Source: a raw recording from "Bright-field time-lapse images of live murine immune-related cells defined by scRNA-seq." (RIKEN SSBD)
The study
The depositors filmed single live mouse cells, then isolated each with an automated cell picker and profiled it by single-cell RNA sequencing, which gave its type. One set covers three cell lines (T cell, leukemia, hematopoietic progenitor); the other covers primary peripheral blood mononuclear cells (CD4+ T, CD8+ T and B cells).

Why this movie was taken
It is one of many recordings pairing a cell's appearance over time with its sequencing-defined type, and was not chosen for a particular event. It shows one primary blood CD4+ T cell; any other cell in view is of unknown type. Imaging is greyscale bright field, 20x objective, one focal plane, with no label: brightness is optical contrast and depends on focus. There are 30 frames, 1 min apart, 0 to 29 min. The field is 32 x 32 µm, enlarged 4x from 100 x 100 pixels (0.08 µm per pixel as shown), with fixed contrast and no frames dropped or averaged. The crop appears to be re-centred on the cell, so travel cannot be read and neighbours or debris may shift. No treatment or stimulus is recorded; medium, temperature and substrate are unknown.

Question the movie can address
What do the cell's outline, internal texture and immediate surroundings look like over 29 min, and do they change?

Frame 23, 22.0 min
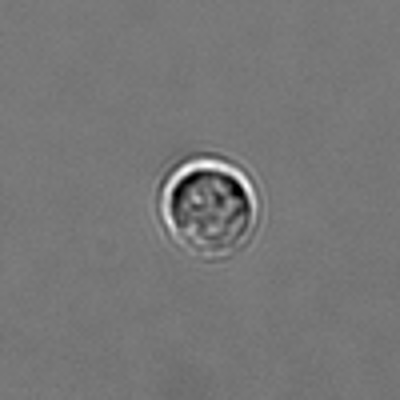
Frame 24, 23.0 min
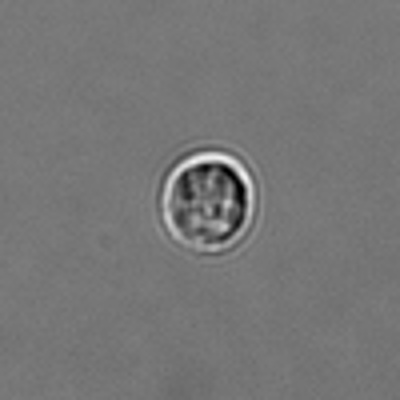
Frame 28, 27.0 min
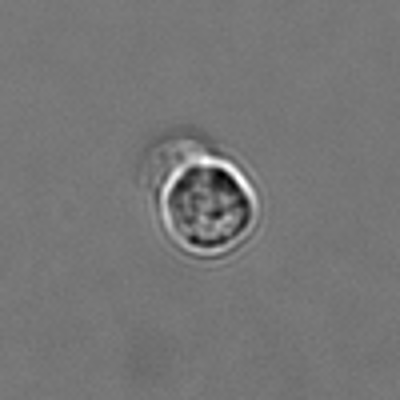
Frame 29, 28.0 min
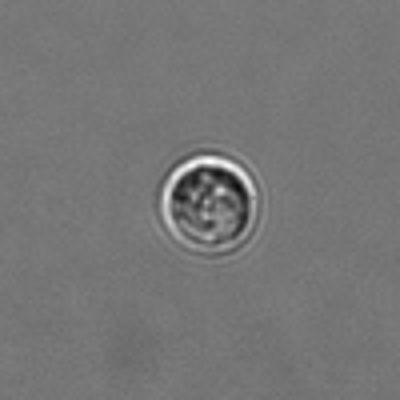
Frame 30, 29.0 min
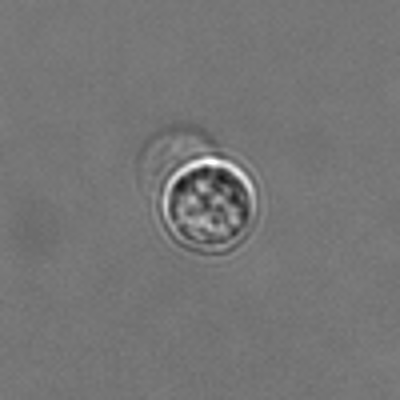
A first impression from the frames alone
A flat, faint lobe about 3 µm deep is present, absent, then present again on one flank while the body stays round. Seen: at 27 and 29 min a low-contrast sheet with a curved outer edge covers about a quarter of the perimeter. It shows two dark spots at 27 min and weak streaks at 29 min. No sheet is visible at 28 min, when the body is almost circular. The strong body rim runs unbroken past the base of the sheet, and body size hardly changes. Established: lamellae are thin actin sheets; blebs are usually rounder and live for a minute or two. Inference: the unbroken rim suggests that the sheet lies above or below the body's widest plane. It could be a basal lamella under a lifted round cell, or a separate thin partner such as a red cell ghost or platelet that is sometimes hidden by the body. The similar site and curvature in both frames favour one lasting object, while the clean outline at 28 min favours remaking within a minute. A round, unpolarised resting T cell with such a large sheet is not explained by the background.

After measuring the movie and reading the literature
Round T cell briefly shows a thin sheet
One round blood T cell (1 of 1 recording) showed a thin, faint sheet about 3.7 micrometres deep on one side in 2 of its last 3 frames, just after 26 minutes of hardly moving; what the sheet is, and whether it has to do with the movement, is untested.

A resting blood T cell is normally a smooth ball; a thin sheet of membrane is what a crawling T cell pushes out in front. This one CD4+ cell stays a ball, yet in 2 of its last 3 frames (27 and 29 min) a faint sheet covers about a quarter of its edge. Its signal is 7.1, 2.0 and 5.8 times noise at 27, 28 and 29 min, so both presence and absence are real. It reaches about 3.7 um beyond the rim, while the body radius stays near 3.5 um.

What it is remains untested: there is no membrane label, contact image or faster recording. The frames are single exposures, enlarged fourfold with fixed contrast and not averaged, so projection or averaging cannot have made the sheet. The re-centred crop and the end at 29 min do hide its travel and fate, and minute sampling cannot tell a lasting object from a remade one.

The best reading is the cell's own short-lived lamellipodium, about 65%. A polarised CD8+ cell makes sheets of the same faint look, and smaller one-frame crescents appear on this cell at 1, 9, 17, 19 and 21 min. Against it, 0 of 4 other round cells show such a sheet in the frames viewed. An attached platelet, ghost or debris stays possible, about 22%.

The first reader could not read movement. The background shows that the cell was almost still for 26 min (net 1.3 um), then shifted 3.6, 1.4 and 12.3 um in three minutes. The sheet lies opposite the shift in 2 of 2 frames. This fits a cell losing its hold while a last contact, or a front trying to grip, faces upstream. The support is thin: the 28-min shift has no sheet; of six smaller lobes only 1 trails, 3 lead and 2 lie sideways, though on shifts close to measurement jitter; and an apparent preference of lobes for one side vanishes when doubtful or repeated events are handled strictly. The four other round cells drift in the same quadrant, which suggests flow or tilt, but dish or stage movement is not excluded. I give the link between sheet and release about 30%.

No paper was found for this record. The nearest opened work shows naive CD4+ T cells holding on intermittently and being washed off by mild flow (PMC10562802); upstream lamellipods (PMC10651737) and transient lamellipodia (PMC3914813) are also known. What is left is one unpolarised cell with a large sheet in two frames: a modest new case of known behaviour.

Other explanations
1. Separate thin partner (red-cell ghost, platelet, debris) carried along and hidden by the body at 28 min, about 22%. For: same side (within a few degrees) in both frames; a loose round cell could roll. Against: no object of this size in the other 28 frames; different inner texture at 27 and 29 min; likeness to the CD8+ sheet. Not excluded without a label.
2. Bleb, about 9%. For: smooth convex edge, short life. Against: faint flat contrast with streaks; knobs on the B cell are thick and high-contrast.
3. Optical, focus or crop artefact, about 4%. Against: 7.1x and 5.8x noise, own curved edge, sharp body rim in the same frames. The rim is permanently skewed toward the top, which may create or bias the faint small crescents near 210-240 deg.
4. Ordinary crawling led by the sheet. Against: about 170 deg or more from the step in 2 of 2 frames. In the CD8+ cell the angle is within 60 deg in 24 of 29 steps and beyond 90 deg in 2 of 29, but that segmentation failed on the main movie, so the comparison is only supportive.
5. Stage jump or dish shift behind the late displacement: not excluded; the link to the sheet would be coincidence.

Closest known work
Nearest: PMC10562802 (passages read): human naive CD4+ T cells adhere intermittently to ICAM-1; non-adherent cells swim at 6.2 um/min, adherent cells crawl at 14.2; 0.2 dyn flow washes away cells that switch to the non-adherent regime. Same: possible alternation between held and carried. Differs: human, ICAM-1 and chemokine, polarised cells. Left as new: only a large faint sheet on an unpolarised mouse cell, opposite its displacement, in 2 frames of 1 cell.
PMC10651737 (review, passages read): T cells on ICAM-1 migrate upstream with an adherent lamellipod and detached uropod. Same: upstream-facing sheet. Differs: crawling cells under imposed flow.
PMC3914813 (modelling paper, passages read): lamellipodia repeatedly appear and retract in all directions. Same: transient cycle. Differs: not lymphocytes.
PMC7028084 (not opened; abstract): blebbing in primary T cells with partial Arp2/3 loss; bears on the bleb rival.
PMC6527389 (not opened; abstract): CD4+ T cells migrate upstream after arrest on ICAM-1.

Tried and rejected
Fixed-mask registration gave false zero shifts; replaced by masked correlation. Zero-shift background patterns were compared between movies: none shared. Threshold segmentation of sheet area in the main movie caught halo rings in nearly every frame, giving wrong angles of 129 and 145 deg at 27 and 29 min; not used, and the CD8+ numbers from the same code are treated as supportive only. The outer-annulus measure in other movies is confounded by beads and non-round shapes. The directional preference of all lobes is withdrawn. Same-plate comparison blocked. Rolling at 28 min could not be tested because internal texture changes from minute to minute.

